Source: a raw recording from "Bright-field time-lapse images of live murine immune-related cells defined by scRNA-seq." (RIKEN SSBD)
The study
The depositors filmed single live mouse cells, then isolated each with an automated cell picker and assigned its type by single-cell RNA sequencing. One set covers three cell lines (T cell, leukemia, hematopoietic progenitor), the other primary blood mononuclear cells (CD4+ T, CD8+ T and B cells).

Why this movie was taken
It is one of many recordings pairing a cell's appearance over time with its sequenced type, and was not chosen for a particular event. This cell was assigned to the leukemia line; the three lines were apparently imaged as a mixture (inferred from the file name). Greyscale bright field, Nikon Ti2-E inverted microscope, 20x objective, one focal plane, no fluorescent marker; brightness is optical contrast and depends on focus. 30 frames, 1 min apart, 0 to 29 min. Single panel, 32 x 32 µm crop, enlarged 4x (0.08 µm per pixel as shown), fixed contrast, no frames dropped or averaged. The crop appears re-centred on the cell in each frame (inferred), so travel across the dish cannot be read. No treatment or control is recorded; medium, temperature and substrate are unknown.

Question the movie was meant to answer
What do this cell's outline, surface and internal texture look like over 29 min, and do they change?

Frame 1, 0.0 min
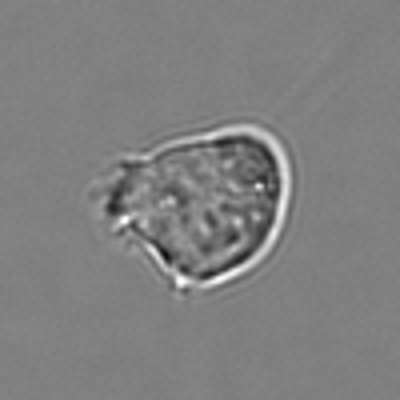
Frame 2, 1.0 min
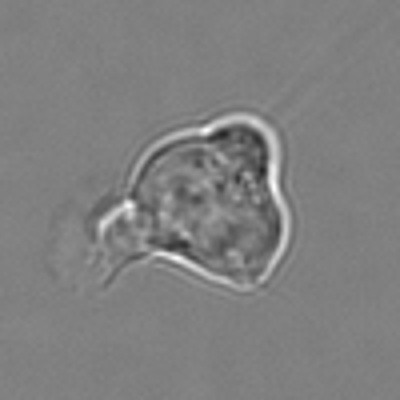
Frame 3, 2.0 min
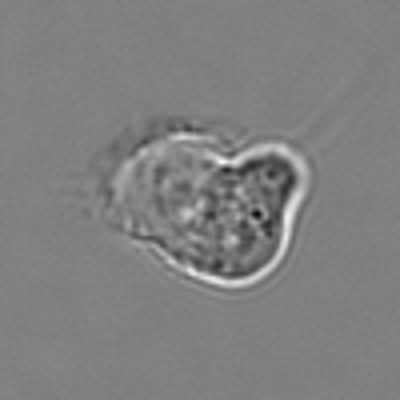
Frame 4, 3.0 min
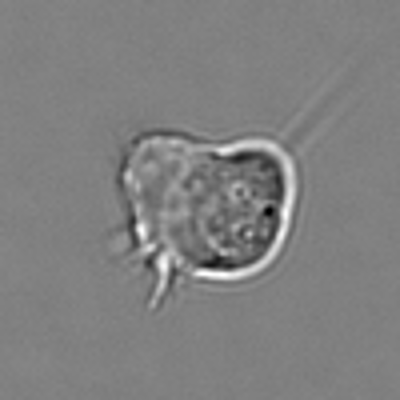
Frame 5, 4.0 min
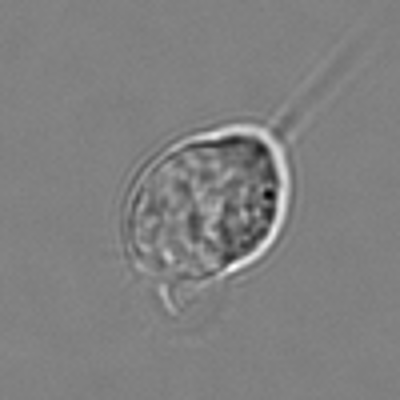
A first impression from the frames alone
A strand longer than the visible field seems joined to the cell's smooth pole for the whole recording. Seen: two parallel bright lines about 2 µm apart with a darker core reach or point to the dome throughout and leave the crop at least 10 µm away. At 4, 19 and 29 min a small dense spot or angular rim sits where they meet the cell. They stay with the cell although the crop is re-centred on it. Known: single membrane tethers are usually too thin to see directly in plain bright field. Inference: a thicker retraction fibre, a tail, a bundle, or a foreign fibre to which the cell adheres. The background mentions no such structure, and a static rear-like strand on a cell that ruffles this actively is unusual.

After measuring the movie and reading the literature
A ruffling leukemia cell joined to a strand
One constantly ruffling mouse leukemia cell stays joined at its smooth side to a straight strand in all 30 frames over half an hour, and when the cell appears to step about 10 µm away the strand swings as if held somewhere off the cell.

First, what could not be tested. There is no membrane or actin label, no z-stack and no uncropped field, so what the strand is made of, where it ends and whether it touches the cell in depth stay unknown. A hold-out test for one exact fixed anchor also failed in one direction.

What is seen concerns one cell. In 30 of 30 frames a straight strand meets the smooth dome, with direction steady across 29 of 29 steps. The same search in five other movies passes the threshold in 2 of 150 frames, with no steady direction. The strand can be followed 11-12 µm without an end, and nothing continues beyond the cell. Its flanks are about 2.2 µm apart, or seven original pixels, so neither the fourfold enlargement nor the fixed contrast made it. No frames were averaged or dropped. A single focal plane could still show a line above or below the cell as joined. Protrusions are larger on the half facing away in 27 of 30 frames, so the strand sits at a rear-like pole.

The crop is re-centred, which hid the cell's movement. A faint background pattern allows this to be undone. The cell stays mostly within about 3 µm for 20 min, then its strand attachment ends 8.5-13.6 µm away and the strand swings 11-12°. The swing is visible in the raw crops; the step depends on the background pattern, which may belong to the camera, leaving stage drift in. Pooled, one hinge predicts 27 of 30 left-out frames within 2°, and 0 of 200 shuffles do as well. But a hinge fitted on 0-20 min predicts only 4 of 9 later frames, and one fitted on later frames predicts 0 of 21 earlier ones. The safe claim is that strand angle follows cell position as though the strand is held off the cell; a single immobile anchor is not established. The first reader's 'static' should be 'persistent but swinging'.

A self-made trailing strand best explains a retreat of about 10 µm with the join kept, but a loose fibre or a bridge to a cell outside the crop remains open. Strand contrast did not fall with retreat, no material was shown at the old junction, and the strand is not shown to restrain the cell: an unstrung leukemia cell moved less.

The record reports no strands. The nearest paper opened, PMC5352373, shows 10-100 µm links between leukemia cells; anchored tails and tethers are also known. What is left as new is one bright-field example with its swing measured.

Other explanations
1. Foreign fibre or debris stuck to the cell, about 25%. For: straight, steady, absent from 5/5 other movies, visible past the pooled hinge. Against: a rigid fibre fixed in the background frame would not swing 11-12°, and a fibre ending at the cell should leave a gap after a 10 µm retreat unless slack lay under the cell. A loose fibre free to turn is not excluded.
2. Nanotube or post-division bridge to a cell outside the crop, about 14%. For: AML lines make 10-100 µm connections and thicker actin/tubulin links (PMC5352373). Against: no partner is seen. Needs the uncropped field.
3. Line on the dish or in another plane that only overlaps the cell in projection, about 4%. Against: it swings, meets the cell in 30/30 frames and is absent on the far side. One focal plane cannot prove contact.
4. Display, compression or registration artefact for the strand, about 2%. Against: 30/30 frames, absent in five identically processed movies. Stage drift could still change the size of the step and the hinge position.

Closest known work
Nearest: PMC5352373 (opened): leukemia cells joined by 10-100 µm nanotubes, with links over 200 nm containing actin and tubulin common. Same: long straight strand from a live leukemia cell. Differs: human AML, partner cell seen, fluorescence and DIC at 63x.
PMC9786993 (opened): migrating cells leave retraction fibres, about 50 nm, stuck to the dish. Differs: much thinner, adherent cells.
PMC3808352 (opened): neutrophils with poor uropod retraction grow long tails; it cites a thin tail region anchored while the front extends. Differs: mutant or inhibited neutrophils.
PMC4928115 (opened) and PMC8230032 (opened): tethers of rolling neutrophils, 1-30 µm, load-bearing. Differs: flow, about 200 nm thin.
PMC3656870 (opened): THP-1 tethers pulled by AFM. Differs: imposed force.
Left as new: one plain bright-field example in a mouse leukemia line, with the strand's swing measured against the cell's step.

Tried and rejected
Two-way hold-out of the hinge: early fit predicts 4/9 late frames, late fit 0/21 early ones, so one exact fixed point is not established. Asking how far late frames must be shifted for a more distant hinge gave 5 to 25 µm, but the late frames' own scatter drives it, so it is not decisive and gives no support to pure stage drift with a far anchor. Continuation past the cell: none. Kink at the hinge: near slope 5.1, far 2.4°/µm, far angles scatter 3°, undecided. Swelling left at the old junction: coherence -0.03 and -0.07, no better than shuffled, rejected. Camera or dish pattern: fractional offsets sd 0.12 and 0.24 px against 0.29 if uniform, undecided. Strand as cause of confinement: not supported. Registration at 20-21 min is the weakest step (peak 0.27). The unweighted hinge fit is biased short and was replaced. A plot crash in a check was redone in a check. In a check only 1/150 frames in the other movies reached 3.5; with the matched masks of a check it is 2/150.

